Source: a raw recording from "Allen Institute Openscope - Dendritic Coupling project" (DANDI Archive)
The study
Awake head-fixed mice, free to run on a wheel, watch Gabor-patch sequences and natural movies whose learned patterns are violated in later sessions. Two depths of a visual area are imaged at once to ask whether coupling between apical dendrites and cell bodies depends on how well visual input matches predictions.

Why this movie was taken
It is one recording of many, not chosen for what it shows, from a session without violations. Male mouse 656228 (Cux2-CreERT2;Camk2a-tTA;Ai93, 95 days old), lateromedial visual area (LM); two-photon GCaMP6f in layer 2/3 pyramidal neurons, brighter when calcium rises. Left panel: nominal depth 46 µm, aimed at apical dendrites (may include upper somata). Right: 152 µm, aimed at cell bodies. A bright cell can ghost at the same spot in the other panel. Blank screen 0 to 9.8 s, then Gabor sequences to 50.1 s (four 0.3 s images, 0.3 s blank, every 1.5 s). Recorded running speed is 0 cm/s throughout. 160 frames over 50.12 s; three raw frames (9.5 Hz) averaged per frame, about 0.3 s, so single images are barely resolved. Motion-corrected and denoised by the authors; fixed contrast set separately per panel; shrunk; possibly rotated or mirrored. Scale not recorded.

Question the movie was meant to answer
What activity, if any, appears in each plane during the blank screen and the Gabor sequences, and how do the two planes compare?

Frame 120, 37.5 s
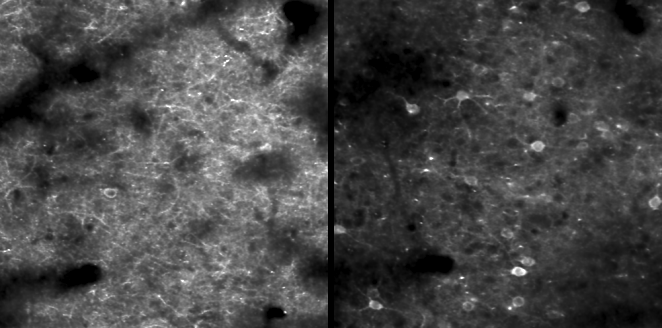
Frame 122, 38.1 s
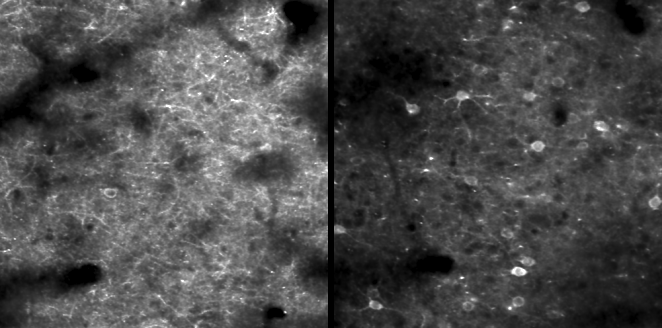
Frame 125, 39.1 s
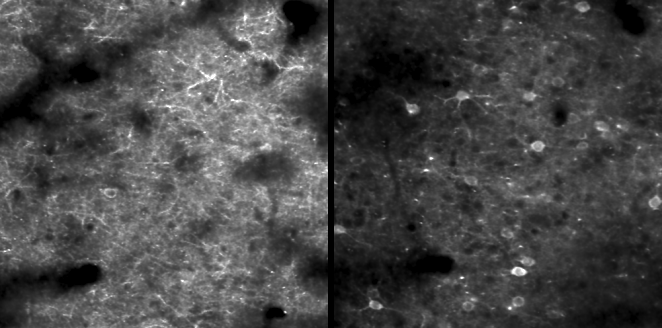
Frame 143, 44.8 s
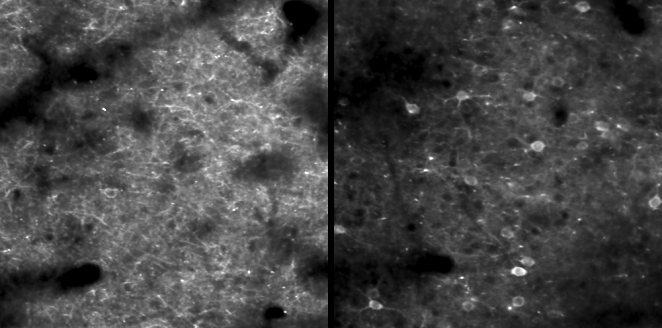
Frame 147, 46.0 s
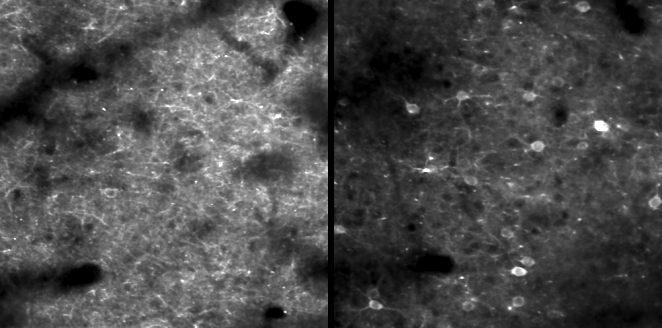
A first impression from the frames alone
A tuft event builds in two steps and peaks after the deep somata have fallen. Seen: tuft branches rise at 38.1 to 38.5 s with several deep somata, then brighten sharply to a peak at 39.1 s, when the strongest deep cells are nearly back to baseline. The fork joins mainly in the second step. Established: tuft dendrites can generate local calcium events, and back-propagating spikes can also fill a tuft. Inference: this could be a dendritic event on top of shared drive, or later spiking of an unseen parent. Slow integration alone is less likely, because the second rise is abrupt. If local, this would be tuft calcium out of step with the soma, which is what the experiment looks for.

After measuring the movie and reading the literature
Dendritic tuft lights up after visible cells fade
Once in one mouse, branches of what looks like one neuron's top tree glowed weakly together with several deeper cells and then most strongly about 0.6 s later, when no deep cell body was newly active, but its own cell body was not identified, so this does not show that the tree acted on its own.

Not tested, and needed: tracing this tuft to its soma, and undenoised 9.5 Hz frames. Without them the cause cannot be settled.

A pyramidal cell's apical tuft can brighten because spikes travel up from its soma, or because it makes its own calcium event. The first reader saw a tuft peak after the visible deep somata had faded and suspected the second.

The event is real: one event in one movie. A branching tree peaks at frame 125, about 39.0 s, at +19% F, with neuropil at baseline and no lateral motion. Frames 122-123 show a weaker rise in the same pixels, 18.9 raw units against 0.03 +/- 0.96 for the mask moved elsewhere. Meanwhile the strongest deep soma falls from +65% to +8%. One detail is wrong: the fork joins the first step as fully as the left arm; the junction, upper-left twig and far-left segment are late.

Processing shaped part of this. Isolated events carry a faint skirt from about 10 movie frames (30 raw frames) before to 10 after, seen before onset in 162 of 176 event times and clear in 11 of 12 panels. Calcium cannot anticipate its event, so I infer leakage by the temporal denoiser; it explains most of the slow ramp. The first step exceeds the skirt, and skirt height depends only weakly on neuropil, but 7.7% of seeds match its excess. Three-frame averaging also blurs its timing. The main peak is too large and too tree-shaped to come from either.

Timing against "the deep somata" does not test coupling, because no parent is identified. Three deep somata are unlikely parents: c1 and (172,26) fire elsewhere with the tuft silent, and c2 fires at 127-128 without a tuft bump. Against my reading, soma (131,39) fires only with the first step and is not ruled out; were it the parent, the second step would be a tuft event without somatic output. No deep soma switches on at 124-126, but one thin plane misses most parents.

I favour two bouts of spiking in one unseen L2/3 neuron, the weaker lighting only some branches. Print supports tuft-wide events shared with somata in L5 and L2/3 branches that mostly need bursts before calcium rises, although high-frequency bursts are unreported in L2/3 in vivo. The two-step form was seen in 0 of 5 other movies; clean superficial events with no new deep rise in the same frame were seen in 4 of 5, only two of them also free of deep rises in the four frames before. No paper for this dataset was found.

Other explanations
1. Tuft calcium event without matching somatic spikes: about 15%. For: no visible soma at the peak; unequal branches; candidate parent (131,39) silent by then. Against: parent untraced; tuft-only events rare in L5 print; the deep plane misses most possible parents. Not excluded.
2. Two neurons with overlapping tufts: about 13%. For: some step-1 filaments are absent at the peak, and branch ratios run from 1.7 to 25% or more. Against: step 1 matches the arms and fork within 2 px.
3. Step 1 made by the denoiser: about 9%. For: skirts precede onset in 162 of 176 event times; 7.7% of seeds match the excess; step 1 falls on a whole-field rise. Tested: skirt height rises only 1.5% of peak per 1% neuropil (r = 0.14), so the 1.3-1.6% rise here predicts about 2%, against an observed 18% excess; but with neuropil up 1% or more the 95th percentile of the skirt residual is 25%, so a single event cannot exclude it.
4. Movement: under 2%. Shifts at most 0.05 px, neuropil flat at the peak. No z-shift trace was available.
5. Crosstalk: under 1%. No deep signal above about 1 raw unit under the tuft mask.

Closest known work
Nearest, PMC6974354 (opened): V1 L5 tuft, trunk and soma. Same: tuft-wide transients and the coupling question. Differs: L5, traced somata; nearly all tuft events seen in the soma; branch-specific transients under 3%.
PMC8979587 (opened): L2/3 branches where single back-propagating spikes fail to raise calcium but 5-spike bursts mostly do. Same: could give a branch-unequal weak step then a fuller one. Differs: controlled spikes in identified cells.
PMC6821494 (opened): L2/3 and L5 dendrites in motor cortex; most transients coincide with global events, some branch-specific activity follows them. Differs: contiguous traced dendrite.
PMC10860604 (opened): same mouse line, indicator and stimulus family; dendrites and somata in separate imaging. It cites local L2/3 dendritic bursts by Smith et al. 2013 (not opened).
PMC10766531 (opened): denoisers that rely on adjacent frames, DeepInterpolation among them, can distort fast kinetics. The record does not name its denoiser.
LEFT AS NEW: one example in LM and a measured skirt of about 10 frames either side of events in these denoised files; no new mechanism.

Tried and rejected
Deep-plane search for a parent at 124-126: no soma; one small process, no clear soma there by eye. Same tuft 7 days later: not found. Denoiser gain test: weak effect, not decisive. Stimulus phase: c1, c2 and deep neuropil rank in the top 2% of tested frequencies at the 1.5 s sequence rate; one tuft event cannot be tested. Correlating deep pixels with the tuft was uninformative: best pixels 0.84-0.88 but only about 3-10 raw units. The tuft-only detector counts new rises per frame and misses lingering deep activity; it is a screen. Not run because unavailable: z-stack tracing, raw 9.5 Hz traces, whole-session search, z-shift trace.

